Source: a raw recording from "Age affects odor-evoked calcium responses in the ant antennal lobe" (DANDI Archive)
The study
The authors image odour-evoked calcium signals in the antennal lobe of clonal raider ants (Ooceraea biroi) and ask whether odour coding differs between young, nurse-like ants (about two weeks old) and older, forager-like ants (about two months old). Ants received five general odorants, two alarm pheromones or paraffin oil solvent, with odours at 3% or 48%.

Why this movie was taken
It is one recording of many, not chosen for what it shows. A 61-day-old worker (clonal line B; ie1-DsRed, ObirOrco-QF2, 15xQUAS-GCaMP6s) was given 3% isopropanol, a general odorant, triggered from 2.4 to 7.4 s. GCaMP6s reports calcium in Orco-positive olfactory sensory axons in the glomeruli. Right antennal lobe, two-photon; up is lateral, right anterior, though the picture may be rotated or mirrored. Top: mean of 4 planes, 25-70 µm deep; bottom: 4 planes, 85-130 µm. Left: fluorescence; right: dF/F against the first 3 volumes (dark grey no change, brighter a rise, black a fall). 40 volumes, 1.21 s apart, 0-47.18 s; 0.385 µm per pixel. Only 8 of 33 planes are used, so some glomeruli are missed. Alignment is in x and y only; depth shifts can cause mottling, and bleaching slow dimming.

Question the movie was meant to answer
Does calcium in the antennal lobe of an older ant change with this odour, and if so where and when?

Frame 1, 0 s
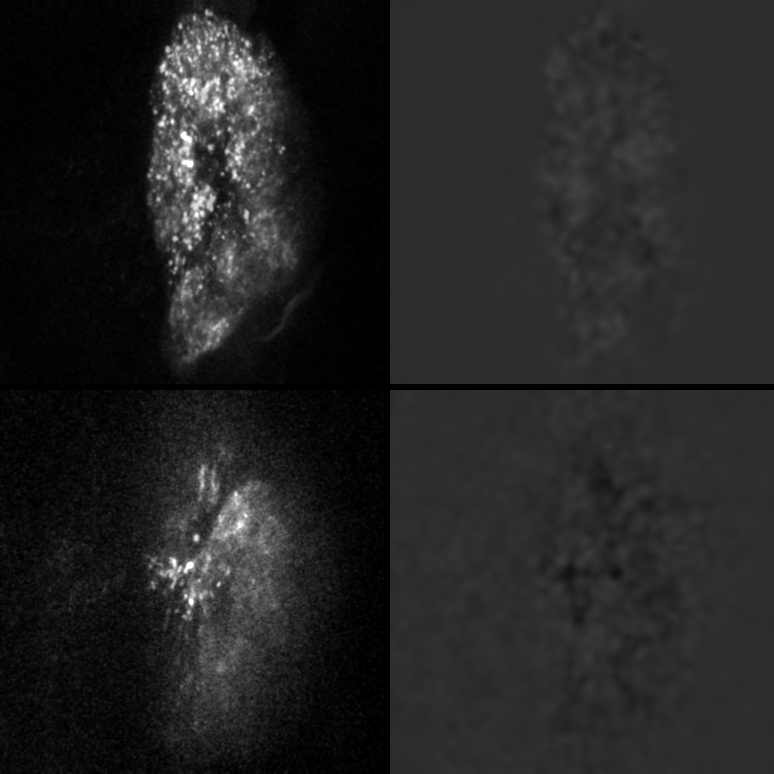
The system is the right antennal lobe of a 61-day-old worker, the first olfactory relay in the ant brain. Sensory neurons in the antenna pair a tuned odorant receptor with the co-receptor Orco. In insects generally, neurons sharing a receptor converge on the same glomerulus, where they synapse onto projection and local neurons; this species has about 500 glomeruli. An odorant opens the receptor channels, spikes travel down the axons, and calcium enters their terminals. GCaMP6s here reports that presynaptic calcium, so a response should appear as a rise confined to particular glomeruli, and the downstream neurons are silent in this view. The experiment asks whether dilute isopropanol recruits any glomeruli at this age.

No odour has been triggered yet, so the lobe is at rest. In the shallow planes, resting GCaMP6s fills a densely punctate neuropil, probably axon terminals and varicosities packed into glomeruli, around a dim core that may hold tracts or other neurites without the sensor. In the deeper planes, clustered bright points and short streaks are probably axon bundles, beside fainter neuropil. Brightness here also reflects sensor amount, so it does not rank activity. Relative fluorescence shows only faint mottling, with no glomerulus-shaped rise; this volume is itself part of the baseline.

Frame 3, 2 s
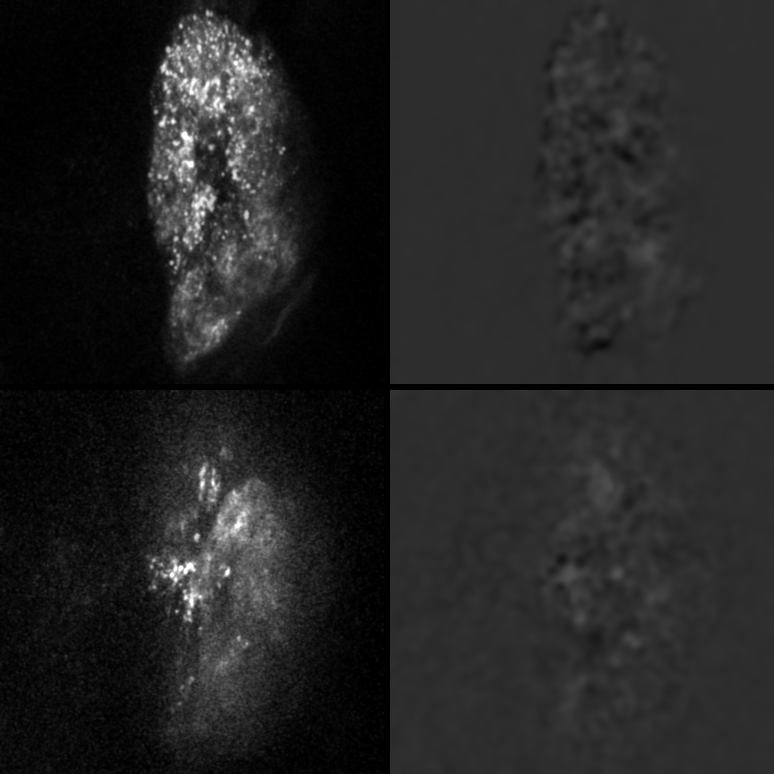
The sensory axons still look mostly at rest: no glomerulus-shaped patch has risen and lasted. The odour is triggered only about as this volume begins, and vapour must still reach the antenna, open receptor channels and drive spikes to the terminals, so an evoked calcium rise is not yet expected. One group of axon streaks just beyond the tip of the deep neuropil is already about 10% brighter, in the same volume as the trigger. That is probably too early for odour, but worth following.

What changes is more likely the brain moving slightly in the living ant. In the deeper planes, the bright axon streaks alter their outline and a few new points appear, as if neighbouring axons had slid into the sampled depths. In the shallow planes, light and dark specks sit side by side, and one end of the lobe flips from a rise at 1 s to a fall now. Muscle contraction or haemolymph pumping could cause this. The faint diffuse rise along one flank follows a dip there at 1 s, and both belong to the baseline, so it sets a noise level rather than showing activation.

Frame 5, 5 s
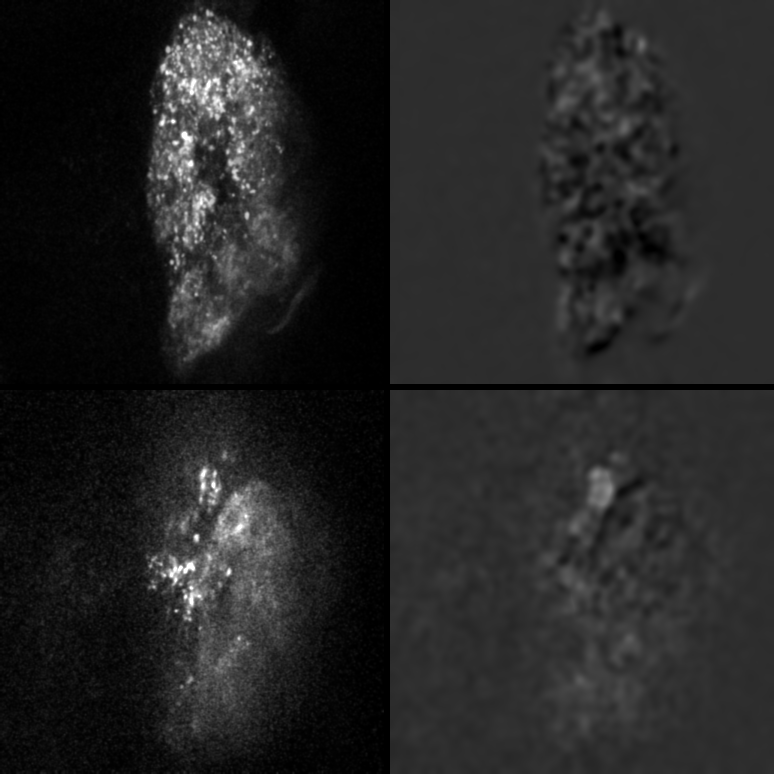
One deep cluster of sensory axons has become the first candidate odour response. Just beyond the tip of the deep neuropil, the group of bright streaks I read as an axon bundle brightens as one compact, glomerulus-sized patch, by about 23% at 4 s and 26% at 5 s. This fits axons sharing one receptor and filling with calcium together as isopropanol reaches the antenna, so these streaks may instead be terminals within a glomerulus.

Movement remains a rival explanation. A rise of about 10% was already there at 2 s, in the volume of odour onset, an extra point has appeared at the bundle's base, and a dark seam now borders the neighbouring neuropil. By 5 s weak, diffuse rises also spread over the deep neuropil farthest from the cluster and the broad end of the shallow lobe, averaging about 6% in each; a wide response could do this, but so could a depth shift of the whole brain. The shallow flank's earlier faint rise turned dark at 4 s and deepens at 5 s, and a thin process outside the lobe sharpens. The lobe has probably changed depth, so this darkening is not evidence of inhibition. Decay after the odour ends at 7.4 s would favour calcium; persistence would leave both explanations open.

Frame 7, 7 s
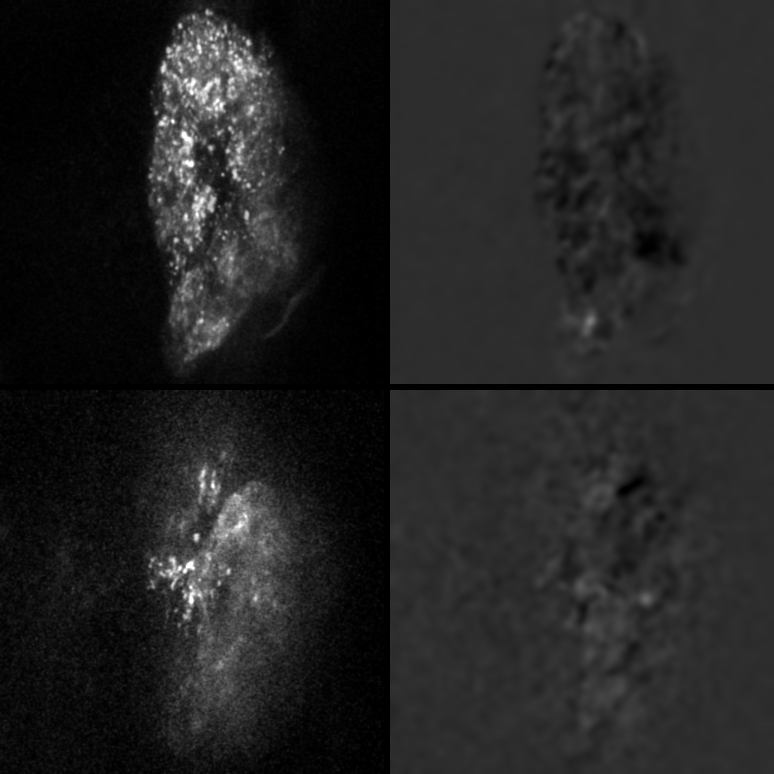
Two small groups of sensory terminals become candidates late in the odour, while the deep cluster loses most of its rise with the odour still commanded on. In the shallow planes, a single punctum about 5 µm wide near the narrow end brightens between 6 and 7 s, its relative fluorescence jumping from near baseline to about 33%, with a weaker rise around it. The lobe's general mottling eases in the same volume, so this is not simply part of a larger displacement. A few axon terminals filling with calcium would fit, though the spot is smaller than a whole glomerulus and could be a bright varicosity moving into focus. In the deep planes, another small spot appears at 6 s and holds at 7 s, with the same two readings.

The deep cluster is strong at 5 s, about 9% at 6 s and only a faint ring at 7 s. If it was calcium, the response was brief, as when receptors adapt or, in flies, GABA acts on the sensory terminals and sharpens their responses (PMC4994068). GCaMP6s could follow such a fall, since in mouse sensory neurons it decays with a time constant near 0.7 s (PMC5898788), so the speed does not settle it. The diffuse rises of 5-6 s have also weakened or gone, as if the brain were shifting back. One shallow flank stays dark as a compact patch: lower calcium is possible there, though displacement remains likelier.

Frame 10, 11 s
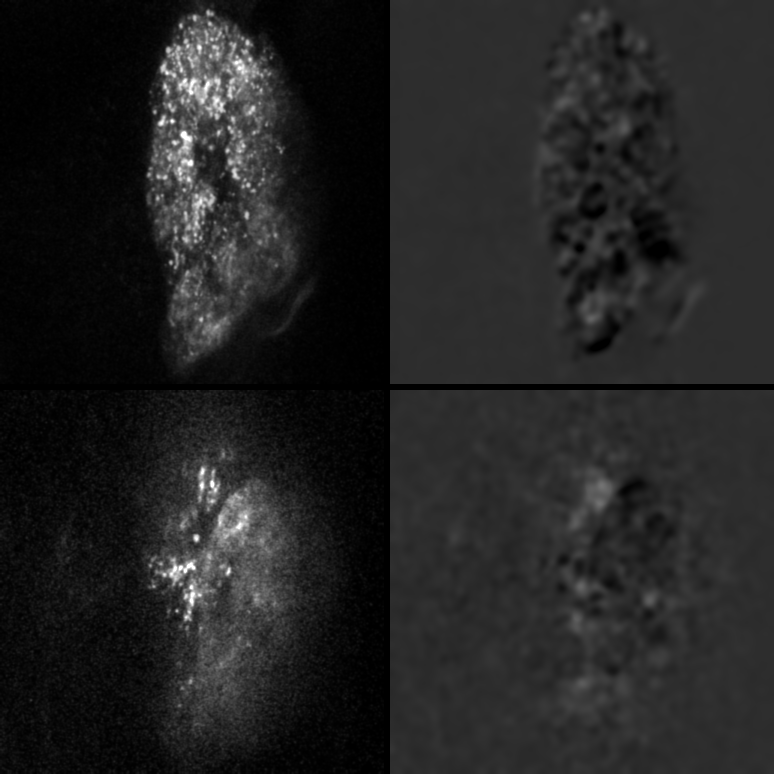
The deep candidate cluster of sensory axons brightens again after the odour command ends, which makes a simple odour response less likely. Its rise returns to 17% at 8 s as a patch with a smaller neighbour, weakens at 10 s and reaches 18% at 11 s. An off-response or late vapour could explain one rebound, but repeated swings alongside other displaced structures point to movement. The rise is stronger at 8 and 11 s, when the thin process outside the shallow lobe shifts against its baseline and an extra point brightens at the bundle's base, so brain movement probably carries these axons in and out of the sampled depths. A small calcium component cannot be excluded.

The narrow-end punctum behaves differently. It stays raised from 7 to 11 s and fades gradually, from about 33% to 19%, without following the cluster's swings. This is nearer what a few responding terminals should do, although the decline outlasts the odour and slow depth drift past a varicosity would look similar.

The shallow lobe is clearly displaced by 11 s: its mottling deepens and one edge of its narrow end darkens sharply. The compact dark flank persists but now breaks into stripes, favouring shifted tissue over inhibited terminals. The small deep spot that appeared at 6 s stays raised throughout, too small and ambiguous to call a responding glomerulus.

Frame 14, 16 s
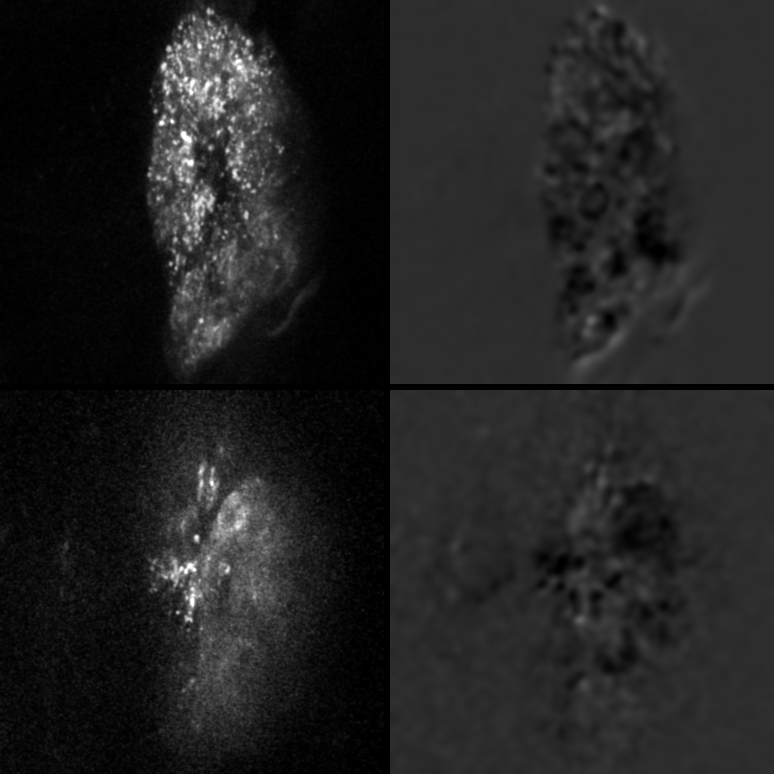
The deep candidate cluster of sensory axons is most likely being carried in and out of the sampled depths, not responding to isopropanol. Its rise vanishes at 12 s, is faint at 13 s, returns to about 22% at 15 s, over 7 s after the odour command ended, and is almost gone at 16 s. The extra point at the bundle's base brightens and dims with it. The dark seam on the neighbouring neuropil is no guide, since it has stayed dark since 6 s whether the cluster is raised or not. The repeats suggest bodily pumping or muscle activity, though volumes 1.21 s apart cannot establish a rhythm.

The small raised deep spot lasts to 15 s, then is lost within one volume as surrounding neuropil darkens, so it probably moves too. The shallow narrow-end punctum is still raised by about 17-24%, now within a faint arc of brighter tissue. A weak, slowly fading calcium signal is possible, but lasting so long after the odour makes a varicosity held in focus as likely. At the same end the lobe's dark edge becomes a bright rim by 16 s, as expected if the tissue boundary shifted outward. The dark flank persists with changing strength and outline; displacement remains likelier than inhibition, but a local calcium fall is not excluded.

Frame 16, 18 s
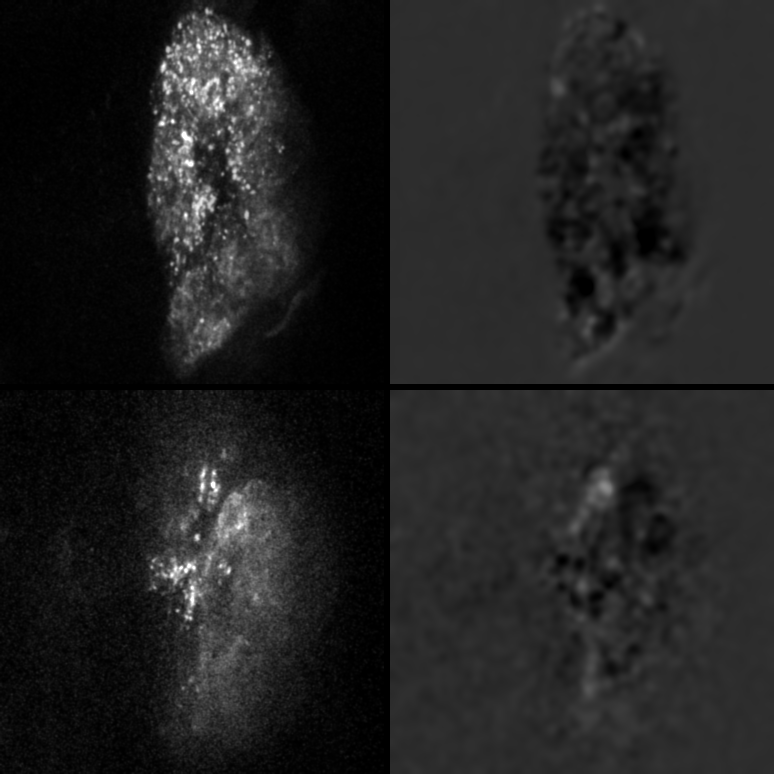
The candidate deep cluster of sensory axons brightens yet again, now more than 10 s after the odour command ended, which further supports tissue movement over a response to isopropanol. Its rise is only a few specks at 17 s, then becomes a compact patch at 18 s with a tail along the edge of the neighbouring neuropil, as expected if a whole bundle slid into the sampled depths. The broad dark area on that neuropil breaks up and shrinks at the same step. Spontaneous firing could also lift calcium here, but would not readily explain both changes.

The shallow lobe moves too: the bright rim at its narrow end disappears at 17 s and partly returns at 18 s. The dark flank persists, and a second compact dark patch near the narrow end deepens at 17 s and holds. Lasting, glomerulus-sized falls could mean lower terminal calcium, but their late deepening amid wider dimming fits depth drift, perhaps with bleaching, better than odour-driven inhibition.

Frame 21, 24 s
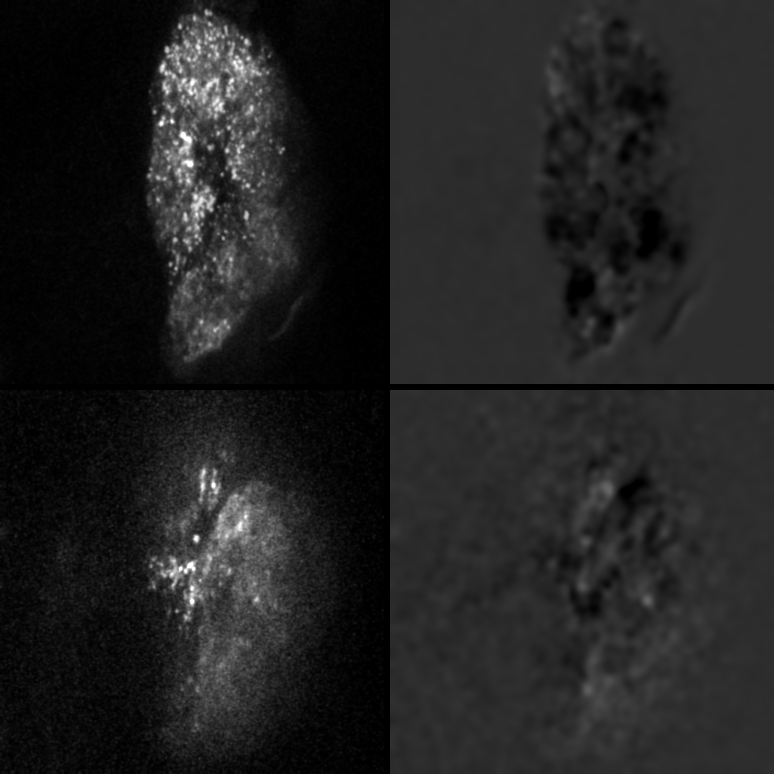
The deep candidate cluster of sensory axons still fluctuates long after isopropanol ended, most likely because the brain keeps moving. Its rise peaks at 19 s as a patch with a tail along the neuropil edge, fades at 21 and 22 s, returns at 23 s and weakens at 24 s. Repeated bursts of spikes could in principle do this, but the neighbouring axon points and neuropil change at the same volumes. However, at 22 s the shallow lobe is clearly displaced, with a dark narrow-end edge and a paired light-dark line along the outside process, while the cluster is faint. That weakens the coupling I drew at 11 s; different depths are scanned at different moments and may shift differently.

The two compact dark patches in the shallow lobe outlast these swings. Steady position would suit a sustained calcium fall in particular terminals, but also a lasting depth offset with bleaching, which I still favour because the outside process also stays displaced. The narrow-end punctum has mostly faded, though it returns to about 16% at 21 s, so some of its brightness depends on position. No whole shallow glomerulus shows a convincing rise.

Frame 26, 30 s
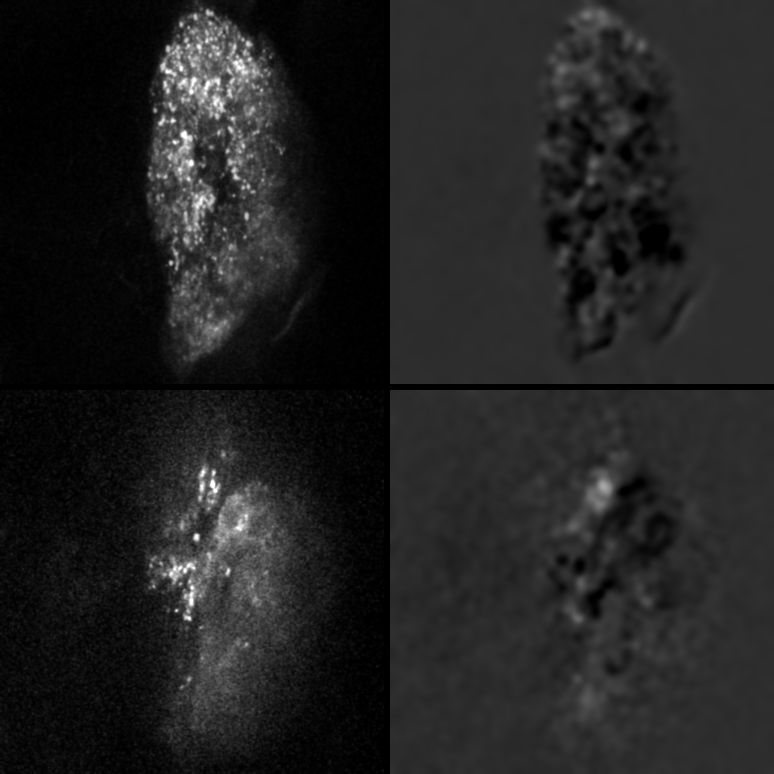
The deep candidate cluster of sensory axons stays near baseline for several volumes, then rises sharply in one step, more than 22 s after the isopropanol command ended. The cluster is faint from 24 to 28 s and nearly lost at 29 s, then strong at 30 s, when its streaks also broaden and new points appear beyond it and within the neighbouring neuropil. Several structures changing together fits axons sliding into the sampled depths; spontaneous firing could lift calcium but is less likely to do all this.

In the deep neuropil, a ring-shaped fall recurs, clearest at 25 and 30 s. It may outline a glomerulus: in honeybees sensory terminals occupy the outer rim, so either a depth shift or lower terminal calcium could draw a ring.

The shallow mottling deepens at 30 s. The flank's dark patch widens while the one near the narrow end shrinks and breaks up, which weakens the case I made at 24 s for sustained, fixed calcium falls.

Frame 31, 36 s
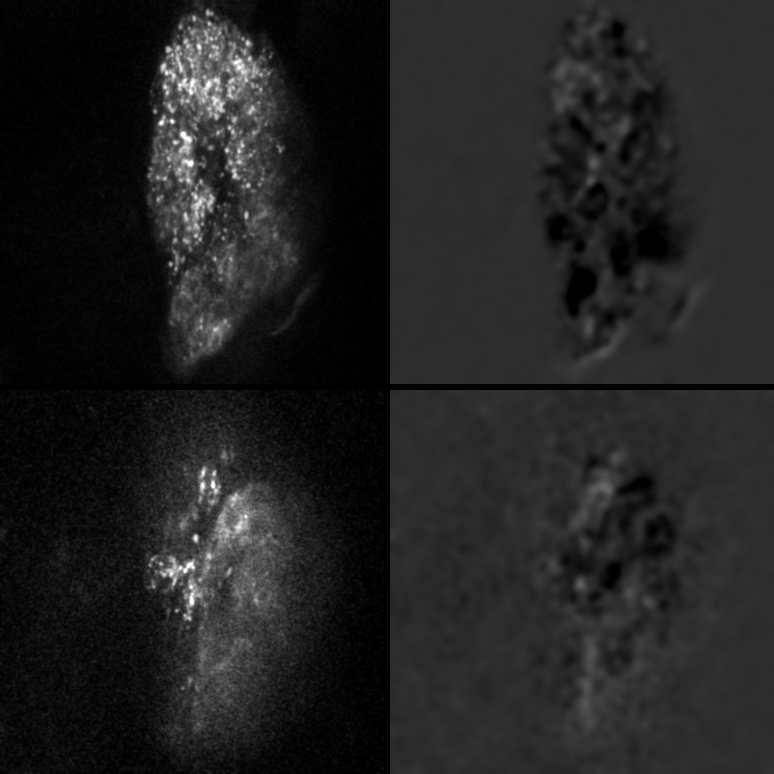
The brain still appears to be moving long after the isopropanol, and no sensory terminals show a convincing late response. The deep candidate cluster of axons fades at 31 s, is strong from 33 to 35 s, then loses most of its rise by 36 s. It is brightest at 30, 33 and 35 s, when the shallow lobe's narrow-end margin is mostly dark, and weakest at 31 and 36 s, when that margin turns bright. This partly restores the coupling I doubted at 24 s, although at 34 s a bright margin accompanies a fairly strong cluster.

A thin line along the deep neuropil's edge sharpens at 34 s and again at 36 s. It is not new: the same line was as clear at 17-23 s and near 29 s, so it is probably a fibre tract or boundary that comes and goes with the sampled depth.

The narrow end's dark patch regrows, so its shrinkage at 30 s was temporary. The flank patch eases at 34 s and returns by 35 s, halving and recovering within two volumes, which argues against a steady calcium fall. Depth shifts remain likelier, but lower calcium in the narrow-end terminals is not excluded.

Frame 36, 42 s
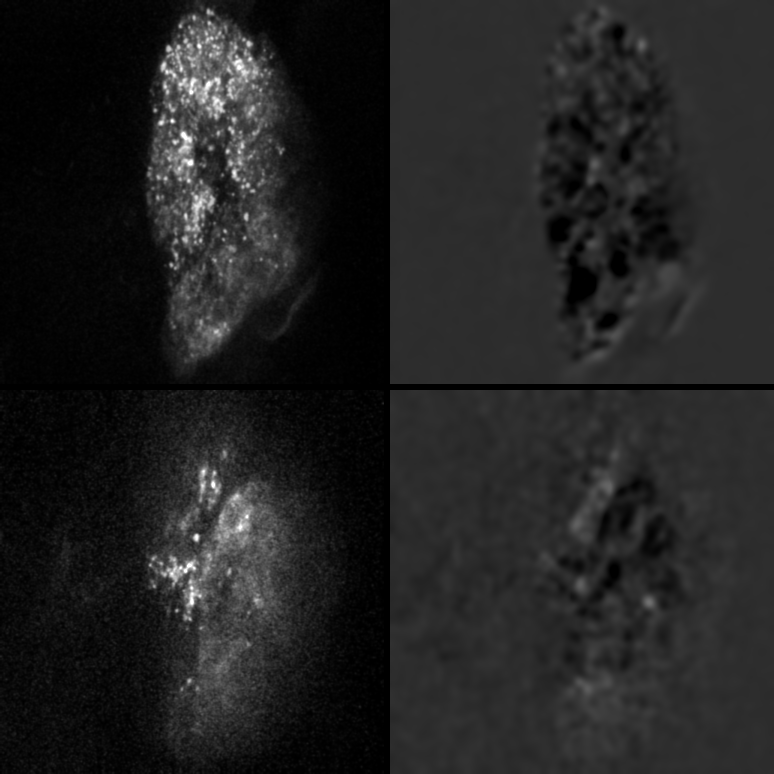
The brain is probably still moving more than 30 s after the isopropanol command ended, so the sensory axons give no clear sign of a delayed odour response. The deep candidate cluster fades to almost nothing by 39 s, returns to about 16% at 40 s, disappears at 41 s and partly recovers at 42 s, with no link to the odour. It is strongest when the shallow narrow-end margin is dark and weak at 38 s when it is bright, which loosely supports shared movement, though at 42 s both are raised. The thin line along the deep neuropil gives way to a diffuse patch, as if that tract left the sampled depths.

Within the deep neuropil, the small spot first seen at 6 s is strong again from 39 s and remains through these swings. Because it has appeared, dimmed and reappeared in the same place, a bright varicosity moving in and out of view is the simpler reading, though spontaneous calcium in a few terminals is possible.

The narrow-end dark patch also persists, so lower terminal calcium there remains possible; the flank patch breaks up by 42 s beside a new faint rise, favouring displacement.

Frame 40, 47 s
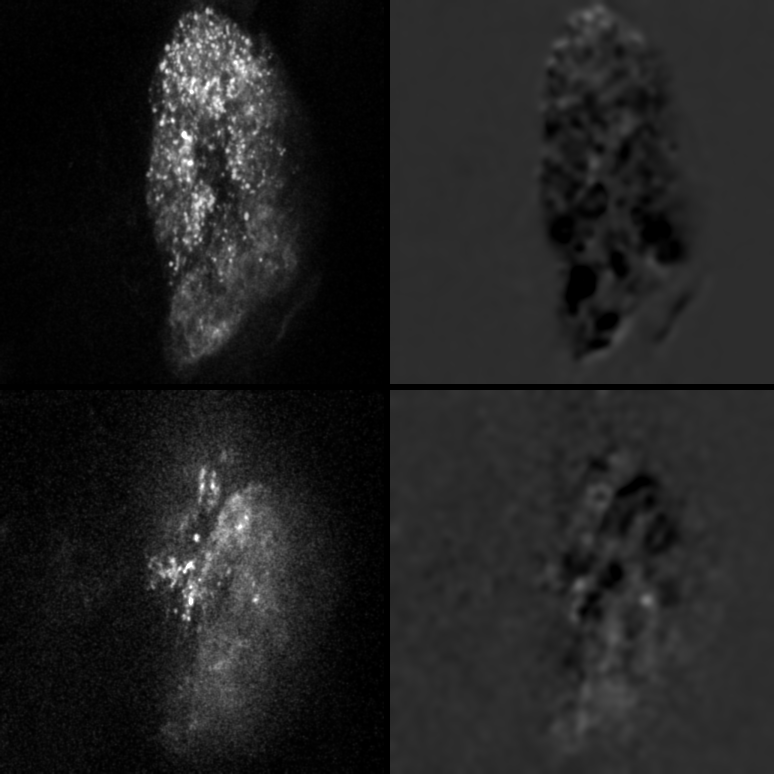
The sensory axons end the recording without a convincing late isopropanol response in the sampled planes, while the brain probably keeps shifting. The deep candidate cluster fades at 45 s, recovers as an elongated strip at 46 s and shrinks to a faint ring at 47 s, again changing shape as well as brightness, as tissue passing through the scanned depths would. It is weak at 45 s when the shallow narrow-end margin is bright, but also at 47 s when that margin has dimmed, so the coupling is only loose.

A diffuse rise of about 5% covers the deep neuropil away from the cluster. It is not a late event: rises of similar size came and went there from 5 s onward, so it probably reflects tissue entering the scanned depths. Its present spread toward the middle of the neuropil is new. The small deep spot persists, brightest at 45 s; one varicosity in view or local spontaneous calcium would both fit. The shallow narrow-end punctum has lost its rise.

The flank's dark patch returns by 45 s, so its break-up at 42 s was temporary. With the lasting narrow-end patch, it leaves lower terminal calcium possible, though depth offset and bleaching remain likelier. Weak responses, or glomeruli in the unused planes, could be missed.

